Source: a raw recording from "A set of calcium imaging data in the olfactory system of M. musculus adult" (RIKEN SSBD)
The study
In vivo two-photon GCaMP imaging of the adult mouse olfactory system, covering sensory neuron cell bodies, their axon terminals in glomeruli, and mitral/tufted (M/T) cells. The collection compares activity during nasal airflow and during odors at several dilutions.

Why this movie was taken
It is trial 4 at airflow rate 200 (probably mL/min) in field anterior3, one of a series of repeated trials at different rates (50, 100, 200 and 300 are listed). It shows M/T cell dendrites in glomeruli of the olfactory bulb. GCaMP (variant not recorded) brightens when calcium rises. Both panels show the same 509 x 509 µm field, 1.99 µm per pixel. Left: fluorescence in gray, fixed contrast, lightly smoothed. Right: dF/F against the mean of 0-9 s, 4 µm blur; black no change, red +30%, yellow +80%, white +150% or more, blue -25%, cyan -50%. There are 104 frames, 0.429 s apart, each a 3-frame running mean, from 0.0 to 44.2 s of a 45 s recording. Stimulus times are not recorded; onset near 13 s is only inferred from sampled trials of the series, and the end is unknown. No motion or bleaching correction; single sniffs cannot be resolved, and fast flicker or banding may be aliasing.

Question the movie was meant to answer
Does M/T dendrite fluorescence change during nasal airflow at this rate, and if so when, where and in which direction?

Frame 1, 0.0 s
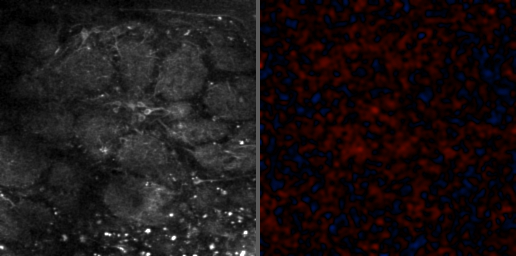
The mitral and tufted cells filmed here send apical dendrites into glomeruli, where each principal cell typically branches as a tuft inside just one. Olfactory sensory neurons expressing the same receptor converge on that glomerulus and release glutamate onto the tufts, while periglomerular and short-axon cells shape the input, largely by inhibition. GCaMP in the dendrites reports calcium entering through voltage-gated channels and glutamate receptors. In other work, many sensory neurons also respond to mechanical stimulation, so airflow alone can drive the bulb. This trial asks whether airflow at rate 200 excites or suppresses particular glomeruli.

The tufts now appear to be at rest, with ongoing low activity. Their intermingled fine branches give the rounded glomeruli, many roughly 80-120 µm across, a dim, even glow, separated by darker gaps where unlabelled juxtaglomerular cells probably lie. Brighter branched processes crossing these gaps are probably dendrites of labelled tufted cells. The dF/F is a weak mottle near zero, mostly slightly positive, with a faint elevation over a central glomerulus. That could be spontaneous or breathing-linked input, or slight bleaching across the baseline window; one frame cannot tell. No glomerulus stands out as strongly active or suppressed.

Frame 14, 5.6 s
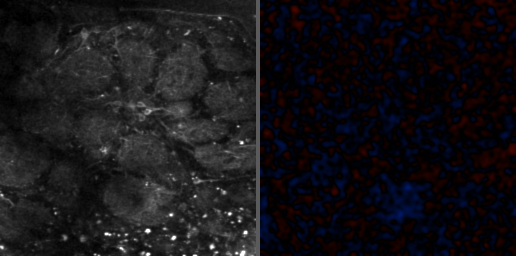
The tufts stay near rest, but two glomeruli are fluctuating on their own before the inferred airflow onset. A glomerulus at the upper right edge rises by about 3% around 1.7-2.1 s and falls below its average by 3.0 s. In the large lower glomerulus, the brighter side, where tuft dendrites are probably denser or more active, then dims: a weak negative patch appears around 4.7 s and reaches about -4% by 5.6 s, while most neighbours stay within about 1-2% of zero. Because dF/F is measured against the 0-9 s mean, calcium there is below its own recent average. The tufts have probably paused in ongoing, perhaps breathing-linked firing, through weaker sensory input or stronger periglomerular inhibition. A small focal-plane shift is possible, but nearby processes keep their sharpness and position.

The field-wide positive signal at the start was gone by 0.9 s, so slow bleaching is an unlikely cause; because it was not confined to glomeruli, it may reflect the start of scanning or brief movement. Airflow responses must exceed this spontaneous variability.

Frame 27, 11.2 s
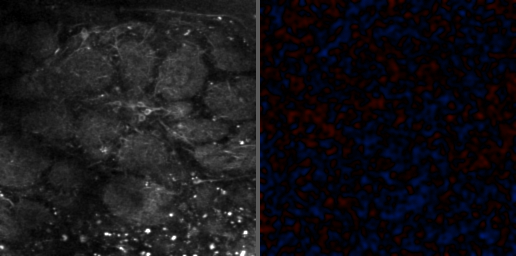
The tufts are still in spontaneous activity, with no sustained or field-wide airflow response before the inferred onset. The dip in the large lower glomerulus persists weakly at 6.4 s and is gone by 7.3 s. Calcium there then rises to about +3% at 7.7-8.2 s, locally about +10% along its upper edge, and the upper right-edge glomerulus gains about 4% at 8.2 s, during a faint, wider increase; by 11.2 s the brighter side of the lower one is again about 3% below baseline. This back-and-forth makes a lasting focal shift unlikely and fits calcium rising and falling with ongoing input, though brief tissue movement could contribute, especially to the wider increase.

From 9.0 to 9.9 s a small patch just beside the lower glomerulus, probably another tuft region, brightens by about 4-8% and is back near zero by 10.3 s. A short burst in a few dendrites, perhaps breathing-linked, could do this, but a single brief rise is weak evidence. Because that patch does not rise with the lower glomerulus, local inputs may be fluctuating separately. A convincing airflow response should therefore outlast these brief changes or fill whole glomeruli.

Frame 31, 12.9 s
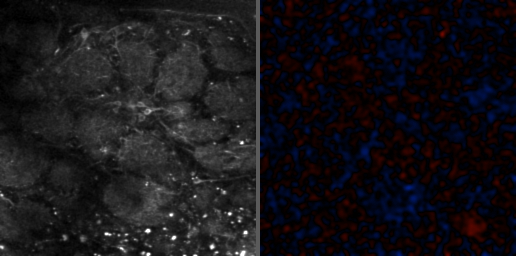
One tuft region now gains calcium while the large lower glomerulus stays below its average. No field-wide airflow response has begun. Among the bright puncta beside that glomerulus, a patch about 40 µm across, smaller than most glomeruli here, is hinted at by 12.0 s, clear by 12.4 s and still up at 12.9 s, at only about +7-9%. Its dendrites are probably receiving a burst of sensory glutamate that opens calcium channels. Because of the 3-frame averaging, even a single brief rise could look this long. Tissue movement past the puncta is possible, though there is no matching dark edge.

The dip in the lower glomerulus has lasted since 11.2 s and is again about 3-4%, deepest along the upper part of its brighter side, fitting reduced drive or local inhibition. Similar dips came earlier, so airflow need not be the cause. The rise falls close to the inferred onset of about 13 s, but three repeat trials at this rate lack it at this time, which favours spontaneous activity over early airflow drive.

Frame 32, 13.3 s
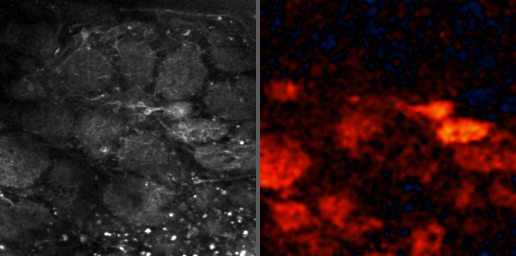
Several glomeruli are now excited together, the first response here that fits airflow drive. Within one frame, calcium rises across whole tufts: by about +40% in two neighbouring glomeruli right of centre, and roughly +15-20% in the large left-edge glomerulus, the one below it and the central one. Sensory axons, activated mechanically or by trace odors in the air, are probably releasing glutamate onto these tufts. The rise extends along a bright process joining the smaller strong glomerulus to a branched, probably tufted, cell, which suggests its dendrite is depolarised or carrying spikes too.

The upper glomeruli are still at baseline, but that need not mean low sensitivity: if lines are scanned from top to bottom, those tufts were probably sampled just before input arrived. Among tufts at the same level the rise still differs sharply, so receptor-defined inputs or local inhibition probably differ between them. The signal fills glomerular outlines, so tissue movement is unlikely. The large lower glomerulus has recovered from its dip without joining in. The patch among the puncta stays near +7%, no larger than before this onset, so it was probably spontaneous. Frame averaging blurs the exact onset.

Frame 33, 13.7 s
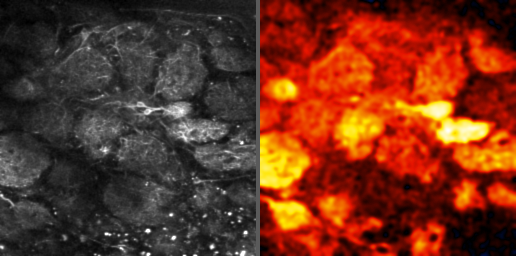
Airflow now appears to be exciting most of the tufts in the field, not just a few. The two glomeruli right of centre have nearly tripled their rise to about +115-120%, and the left-edge, central and small upper-left glomeruli reach about +65-80%. Calcium also climbs to about +60% along the process to the branched, probably tufted, cell, fitting depolarisation or spikes spreading through its dendrite.

The upper glomeruli have joined together at about +30-40%. Their lag is probably not slower recruitment: strongly and weakly responding tufts at one level join in the same frame, as expected if lines are scanned from top to bottom. In two repeat trials at this rate, with onset slightly earlier in the scan, the same region had already begun to rise in the first response frame.

Selectivity shows instead in response size: the large lower glomerulus and one at the upper right edge gain only about 11% and 17%, perhaps through weak sensory input or strong periglomerular inhibition. The fainter rise between glomeruli is probably dendrites in or out of focus; structures hold their positions, arguing against movement.

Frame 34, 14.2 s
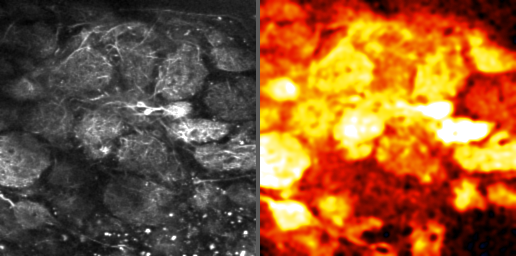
The airflow-timed excitation is still building, with the same ranking of glomeruli. Calcium in the two neighbouring glomeruli right of centre now exceeds the +150% display ceiling, so their peak cannot be read. The left-edge and central glomeruli reach about +120-150%, and most upper ones about +80-100%. Sustained sensory glutamate release probably keeps the tufts depolarised, while calcium accumulates and GCaMP follows with a lag. Frame averaging would turn even an abrupt step into a three-frame ramp, so the climb since 13.3 s need not mean slow recruitment.

Calcium also rises strongly along the process and into the branched, probably tufted, cell, supporting spread of excitation beyond its tuft.

The glomerulus at the upper right edge now rises across its whole outline to about +30%, so it is weakly driven rather than silent. The large lower glomerulus still lags far behind; weak input or local inhibition remain possible. This sharp contrast between neighbours argues against a field-wide brightness artifact.

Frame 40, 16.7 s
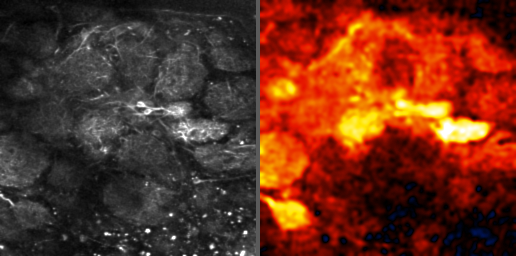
The airflow-timed excitation peaks at about 14.6 s and then fades, but glomeruli recover at different rates. The tufts just below the central glomerulus fall fastest, from about +60% to near +13% by 16.3 s. The left-edge glomerulus drops from about +135%, with part of its tuft at the display ceiling, to roughly +50%, and most upper ones to about +25-50%. The two glomeruli right of centre and the process to the branched, probably tufted, cell stay strongly elevated, at about +90-130%.

In many glomeruli the strongest drive was therefore probably brief, leaving a weaker sustained part. Sensory adaptation or periglomerular inhibition of tufts and axon terminals could explain the decline; glutamate imaging in other work finds adapting input onto these dendrites common (PMC8059884). The end of airflow is less likely, because several glomeruli remain excited. Slow GCaMP decay or saturation may prolong the strongest signals. The weakly driven glomerulus at the upper right edge peaks near +47% and falls by about half to +22%, then edges up to +27%, so it too has a brief and a longer part. The large lower glomerulus peaks at only about +22% and is back near baseline, with scattered negative specks, not clear suppression.

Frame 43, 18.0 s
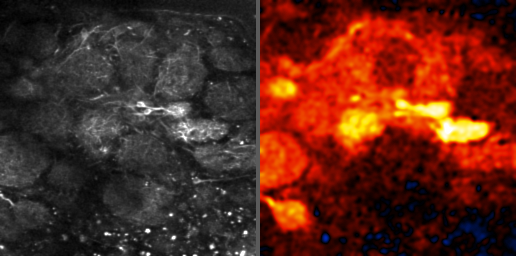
The tufts are separating into a few that stay strongly excited and a majority that keep recovering. The two glomeruli right of centre barely decline and the smaller one even edges up, from about +107% at 17.2 s to +114%, while the process to the branched, probably tufted, cell holds near +80%, more than 3 s after the peak. The left-edge glomerulus meanwhile eases to about +37%, the one below it from about +70% to +47%, and most upper ones to about +25-35%. Slow GCaMP decay alone should lower the strong signals too, so their tufts are probably still driven by sensory glutamate, perhaps reinforced by excitation between tufts of the same glomerulus through glutamate spillover and electrical synapses, known from other work (PMC5776129). Indicator saturation could hide some decline.

The weakly driven glomerulus at the upper right edge falls from about +27% to +13%, mostly after 17.2 s, so its drive is waning too. Faint negative specks among the lower puncta remain too weak and scattered to show suppression.

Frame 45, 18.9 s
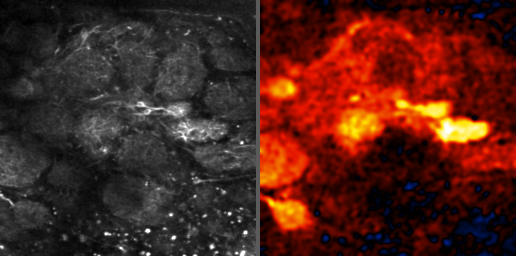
The two strongly driven glomeruli right of centre are starting to part ways. Calcium in the smaller one falls from about +120% to +90-100%, and the process to the branched, probably tufted, cell dims with it. This parallel decline fits one or a few cells whose dendrites follow excitation in their own tuft. The larger neighbour dims only slightly, still reaching the display ceiling at its process-rich end, so its tufts probably receive longer-lasting sensory drive, though indicator saturation could hide part of a fall.

Elsewhere the tufts keep recovering slowly: the central glomerulus eases to about +60-70% and most upper ones to +20-30%, while the one below the left-edge glomerulus stays near +60%. Waning sensory release, inhibition and slow GCaMP decay could all contribute. The tufts just below the central glomerulus are essentially back at baseline, without a convincing undershoot: negative specks there and among the lower puncta remain small and patchy.

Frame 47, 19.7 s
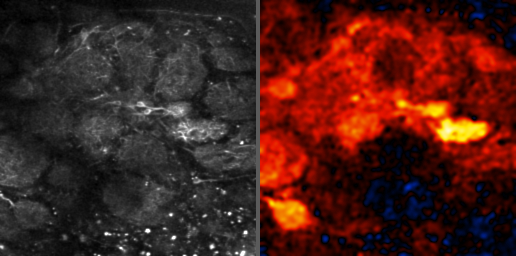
The large lower glomerulus now dips slightly below its own baseline while others are still excited. Weak negative signal, scattered at 18.9 s, merges by 19.7 s across much of its outline, averaging only about -2 to -3% and deepest along the upper part of its brighter side, as in the pre-onset dips. Its tufts may be losing ongoing sensory drive or receiving inhibition from periglomerular and short-axon cells recruited by active neighbours. The earlier dips were as deep, so airflow need not be the cause, and a negative patch among the lower puncta leaves slight movement or bleaching possible.

The uppermost right-edge glomerulus, a well-driven neighbour of the weakly driven one, goes the other way, climbing from about +13% to +21% across its outline, and the weakly driven one edges up to +14-16%. Both changes fit a fresh bout of sensory or breathing-linked input.

The central glomerulus falls from about +50% to +30%, faster than before. The larger strong glomerulus right of centre now drops below +90% on average, so even its long-lasting excitation is waning, while its smaller neighbour and the joined process keep fading.

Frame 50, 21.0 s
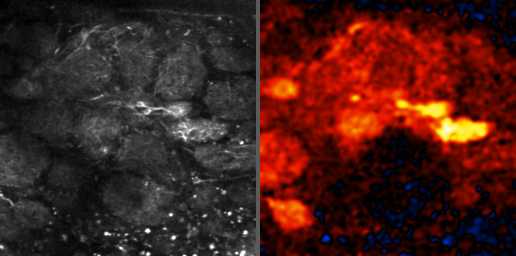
The two strongly driven glomeruli right of centre are being excited again rather than simply fading, and other tufts join them. Calcium in the smaller one climbs from about +65% to +86% between 20.2 and 21.0 s, with the process to the branched, probably tufted, cell rising from +44% to +54%. The larger neighbour regains about 10 points, most at its process-rich end, the small glomerulus near the upper left edge climbs from about +40% to +50%, and the middle upper one gains slightly. Passive GCaMP decay cannot raise the signal, so these tufts are probably receiving fresh sensory glutamate. A rebound near 21-22 s recurs in three repeat trials at this rate, which favours a stimulus-locked change in drive over a chance breath. Because several glomeruli rebound, the process rising too does not show which tuft it serves.

The uppermost right-edge glomerulus does the reverse, losing its second rise and falling from about +20% to +13%. The left-edge glomerulus and the one below it keep easing, to about +26% and +39%, so the change is not a global brightening.

The large lower glomerulus's dip fades back to baseline, so it was transient, like the pre-onset dips, rather than lasting suppression.

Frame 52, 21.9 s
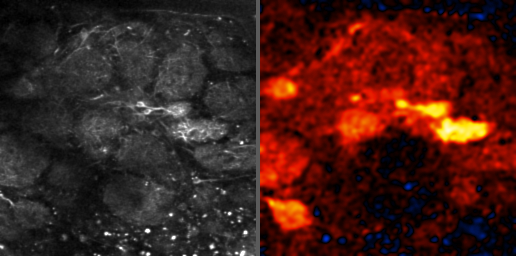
The shared rebound crests and starts to slip while weakly excited tufts keep recovering. The two strongly driven glomeruli right of centre peak at about +90% and +98% around 21.5 s; by 21.9 s the smaller has eased to +80%, with the process to the branched, probably tufted, cell, while the larger stays near +94%. The renewed drive is therefore beginning to lapse, first in the smaller tuft. The broad signal over the upper glomeruli thins from about +20-25% toward +16-19%, fitting waning sensory release, continued inhibition or slow GCaMP clearance.

The small glomerulus near the upper left edge follows the same course, peaking near +55% at 21.5 s and easing to +51%, so a common change in sensory input probably reaches several glomeruli. The central glomerulus barely changes, near +30%, and the one below the left-edge glomerulus edges up from about +39% to +44%.

Persistence does not simply follow peak size, which suggests glomerulus-specific input or inhibition. The large lower glomerulus stays near baseline with scattered negative specks, giving no new sign of suppression.

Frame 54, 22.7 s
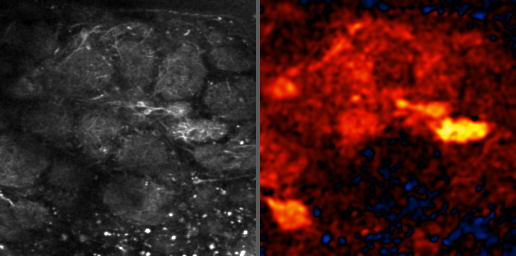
The rebound in the smaller strongly driven glomerulus right of centre ends, while its larger neighbour holds more of its excitation. Calcium in the smaller tuft falls from about +80% to +50% within 0.9 s, and the process to the branched, probably tufted, cell weakens with it. The larger glomerulus eases only from about +94% to +82%. The two had rebounded together but now separate again, so fresh drive to the smaller one has probably lapsed while input to the larger one continues. Stronger local inhibition in the smaller tuft, or saturated indicator in the larger, could also contribute.

The small glomerulus near the upper left edge drops to about +40%, including its inner side, again following the smaller strong tuft. The central glomerulus eases to about +22% and the left-edge one to about +17%, while the one below it barely declines. One upper glomerulus instead gains slightly on its inner side, from about +20% to +28%. This could be renewed sensory or breathing-linked input to some tufts, but the rise is small.

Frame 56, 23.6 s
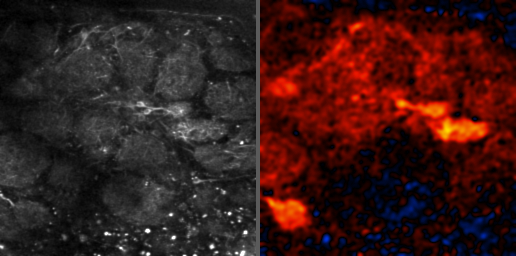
The remaining excitation now begins to fall in most driven glomeruli, fastest in the larger strongly driven one right of centre. Calcium in that tuft eases from about +82% to +73% at 23.2 s, then drops to +50% by 23.6 s, leaving its process-rich end highest. In the last of these steps its smaller neighbour goes from about +54% to +45%, the process to the branched, probably tufted, cell from +38% to +31%, the small upper-left glomerulus from +38% to +31%, and the upper and central ones by about a fifth or more. So quick a fall shows that GCaMP and calcium clearance can be fast here, so slow decay alone is unlikely to explain the earlier plateau. Continued sensory input probably held it up and is now lapsing in many glomeruli at once, or periglomerular inhibition has strengthened.

The central glomerulus fades to about +14% and no longer stands out from its surroundings, while the one below the left-edge glomerulus eases to about +36%. The tissue keeps its position, so movement is unlikely. Weak negative signal, about -2 to -3%, gathers again on the brighter side of the large lower glomerulus, another small dip like those before onset.

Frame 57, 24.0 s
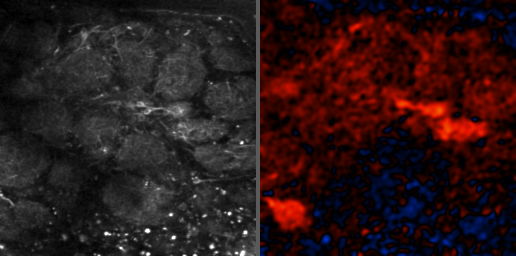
The excited tufts lose calcium together, and the shared fall steepens. Within one frame, the larger strongly driven glomerulus right of centre falls from about +50% to +29%, its smaller neighbour from +45% to +33% and the process to the branched, probably tufted, cell from +31% to +21%. The glomerulus below the left-edge one, slow to recover until now, drops from about +36% to +24%, the small one near the upper left edge from +31% to +19%, and the upper glomeruli thin to about +10%.

A shared loss of sensory glutamate release would explain this, probably because airflow stopped about 10-11 s after its inferred onset. Three repeat trials at this rate and one at 300 fall at the same time, which fits a programmed stop better than a chance pause in breathing or a spontaneous wave of inhibition. Structures stay in place and sharp, so movement is an unlikely cause.

The large lower glomerulus stays about 2-3% below baseline, and weak negative signal now reaches the tufts just below the central glomerulus. This could be lost ongoing drive or inhibition, but is too faint to call suppression.

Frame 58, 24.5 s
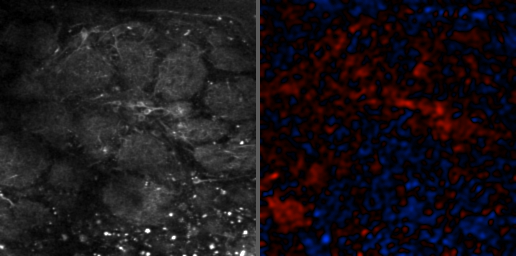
The shared loss of excitation continues, and most tufts are now back near rest. Within one frame, the larger strongly driven glomerulus right of centre falls from about +29% to +7%. Its smaller neighbour drops to about +12% and the process to the branched, probably tufted, cell to +7%, and the upper glomeruli break into a weak mix around zero. Sensory glutamate release has probably fallen across many glomeruli at once, which strengthens the case that airflow ended near 24 s; the same collapse at the same time in repeat trials makes a chance breathing pause unlikely. The fall takes about four averaged frames at every level of the field, so frame averaging and calcium clearance could stretch an abrupt stop into this decline.

The glomerulus below the left-edge one also drops, from about +24% to +10%, but stays elevated across its tuft, perhaps through residual input or slower calcium clearance. Weak negative signal, about -2%, spreads over the tufts just below the central glomerulus, fitting lost ongoing drive or inhibition. Its patchy reach beyond glomeruli leaves slight movement or bleaching possible.

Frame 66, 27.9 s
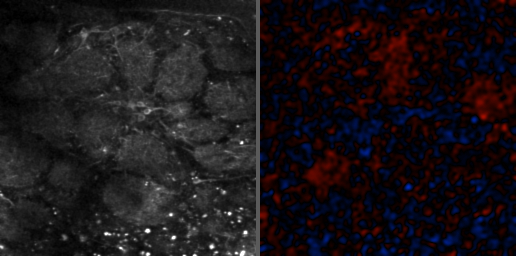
The airflow-timed excitation has ended, leaving weak aftereffects that differ between glomeruli. By 25.7 s the two strongly driven glomeruli right of centre and the one below the left-edge glomerulus are near baseline. The central glomerulus instead dips to about -4 to -5% from 24.9 s and is still near -3% at 27.9 s. A similar dip follows airflow in three repeat trials at this rate, so it is probably real, through lost ongoing drive or lingering inhibition; in other work, dips in these cells mostly follow reduced glutamate input (PMC8059884). The process to the branched cell is only faintly negative along one edge.

Three other tufts gain calcium. A small glomerulus between the left-edge and large lower ones holds about +4% from 24.9 s and reaches +6%, the middle upper one builds by 27.0 s to about +6%, and the right-edge one jumps to about +6% at 27.9 s from just below baseline. The first recurs in every repeat trial checked, so it is probably a delayed consequence of airflow ending, such as rebound as inhibition lifts. The right-edge jump does not recur at this time and may be spontaneous. Paired bright and dark spots suggest slight drift, but rises filling whole glomeruli are harder to explain that way.

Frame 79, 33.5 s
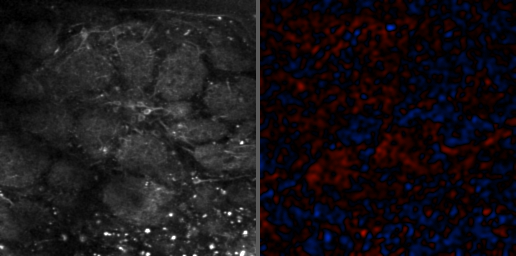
Weak, glomerulus-specific activity continues after airflow, while the strongly driven glomeruli stay close to baseline. The right-edge glomerulus loses its gain of about 6% by 29.2 s. The middle upper one falls to about +2% at 28.8 s, returns to +7% at 30.9 s and is down to +3% by 32.6 s. The small glomerulus between the left-edge and large lower ones stays up by about +5-8%. From about 30 s, the tufts just below the central glomerulus, above the large lower one, also gain about +3-4%. This gain and that of the small glomerulus recur at these times in three repeat trials at this rate, so they are probably slow consequences of the stimulus, such as rebound from inhibition or recovering sensory input, rather than independent spontaneous bouts.

The larger strongly driven glomerulus averages only about -1 to -2% and its smaller neighbour about -3%, while the central glomerulus recovers to about -2%. The stronger negative signal, about -5%, is confined to thin lines along the larger glomerulus's edge and the process to the branched, probably tufted, cell. Paired bright and dark borders and a drift of about half a micrometre fit slight tissue movement, so I would not call this lasting inhibition.

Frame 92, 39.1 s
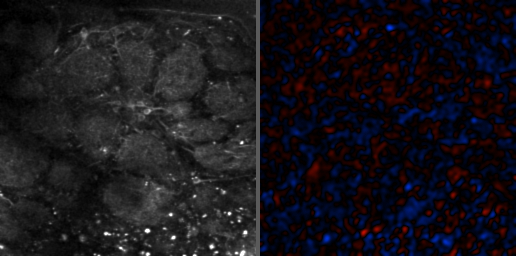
The tufts are settling toward rest, with the last weak bouts ending one glomerulus at a time and no second airflow-like response. The right-edge glomerulus rises twice more, to about +5% at 33.9 and 34.7 s, and is near baseline by 35.2 s; it fluctuated by similar amounts before airflow, so this is probably spontaneous. The glomerulus just above the large lower one holds about +4-5% across its tuft through 35.2 s, then returns near baseline by 36.0 s. The small one between the left-edge and large lower glomeruli fades by 34.3 s and returns weakly from 36.0 s, but then keeps calcium mainly along its outer edge. A few still-active dendrites could give this edge signal, though darker signal beside it makes slight drift possible.

The larger strongly driven glomerulus stays within about 1% of baseline from 34.7 to 37.8 s, while its smaller neighbour remains about 3-4% below. The process to the branched, probably tufted, cell stays negative only along one edge, which fits drift of a thin structure better than reduced firing. The large lower glomerulus dips again faintly, by about 2-3%, on its brighter side by 39.1 s.

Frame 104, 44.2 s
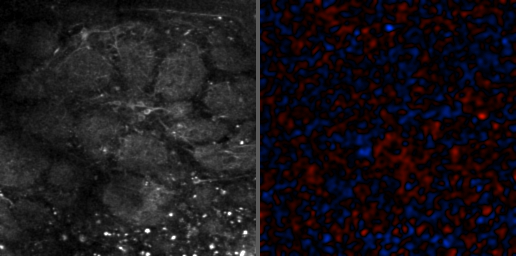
The tufts end the recording near rest, with no second airflow-like response. The large lower glomerulus recovers from its dip by 40.8 s, dips again by about 2-3% on its brighter side around 42.0-43.3 s and recovers by 44.2 s, as it did before onset, so its input probably just fluctuates. The larger glomerulus right of centre gains faint, patchy calcium at 43.3 s, about +3%, too weak to call renewed drive. In the last frame, the glomerulus just above the large lower one rises to about +4%. Spontaneous sensory input could do this, but the signal spills past its border beside a dimming punctum, so slight drift is as likely. The process to the branched, probably tufted, cell stays negative along one edge, with the same ambiguity.

Overall, this trial shows broad but graded excitation from about 13.3 s, peaking near 14.6 s and lasting longest in a few glomeruli until about 24 s. Its onset, peak and end recur in three repeat trials at this rate, which ties it to the stimulus. A weak dip in the central glomerulus follows, without strong or lasting suppression elsewhere.

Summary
Mitral and tufted cells receive sensory glutamate through dendritic tufts in glomeruli, and GCaMP there reports the resulting calcium, shaped by local inhibition. Until about 12.9 s the tufts stayed near rest, with fluctuations of about 3-4% in the large lower and right-edge glomeruli. At 13.3 s calcium rose in several glomeruli, by 13.7 s in most of the field, and it peaked near 14.6 s; the later start of the upper glomeruli is probably scan order. Two neighbouring glomeruli right of centre exceeded +150%, while the large lower one reached only about +22%.

Many glomeruli then faded within 2-3 s to a weaker plateau, while the two strongest and the one below the left-edge glomerulus stayed more excited. The strong pair and the small upper-left glomerulus rebounded near 21 s. Between 23.2 and 24.9 s the remaining excitation fell together, probably because airflow stopped. Weak aftereffects followed: the central glomerulus dipped by about 4-5%, and a few others rose by about 5-8%. The tufts ended near rest at 44.2 s. Sensory adaptation and periglomerular inhibition could explain the uneven decay, but neither was measured.

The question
Yes: dendritic calcium changed, mainly upward. The rise began at 13.3 s, spread across most glomeruli by 13.7 s, peaked near 14.6 s and was largely gone by 24.5 s. It was strongest in the two neighbours right of centre, strong at the left edge and centre, and weakest in the large lower glomerulus. The frames at 13.7, 19.7 and 24.0 s show this, against rest at 0.0 and 44.2 s. Three repeat trials at this rate give the same peak, rebound and end times, so the response is locked to the stimulus. The sustained part (18-23 s, averaged over the field) was about +15% in all four trials, near zero in one trial at rate 50 and +23% in one at 300, while the early peak differed little, though display saturation hides the largest responses. Sustained activity therefore probably depends on flow rate. Dips during airflow were no larger than those before it; the weak dip afterwards in the central glomerulus recurred in the repeat trials. Stimulus times are unrecorded, and no airflow-free control was available, so mechanical drive and trace odors cannot be separated.

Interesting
1. Response size did not fully predict duration. The left-edge glomerulus and the one below it both peaked near +135%, yet at 21.9 s they stood at about +26% and +44%. Receptor-specific adaptation or local inhibition could explain this. I am fairly confident of the difference here, but not of its cause. Imaging of the axon terminals and blocking presynaptic inhibition would test it.

2. The process to the branched, probably tufted, cell is continuous with the smaller strong glomerulus and rose, fell and rebounded with it. Other glomeruli followed nearly the same time course, so timing alone does not show which tuft it serves. Confidence is low to moderate. Filling the cell and tracing it in three dimensions, with faster imaging, would test this.

3. The large lower glomerulus responded only weakly, yet dipped by 2-4% before, during and after the response; the right-edge glomerulus fluctuated as much. Both may have ongoing input but little airflow sensitivity, or be held down by inhibition. I am confident of the weak response, less so of what the dips mean. Recorded breathing, odor tests and local inhibition block would separate these.

4. After airflow, the small glomerulus between the left-edge and large lower ones rose by about 5-8% for several seconds, and did so in all five other trials opened. This looks like a delayed effect of the stimulus, perhaps rebound from inhibition, rather than chance activity. Confidence in the recurrence is good, in the mechanism low; varying airflow duration would test it.

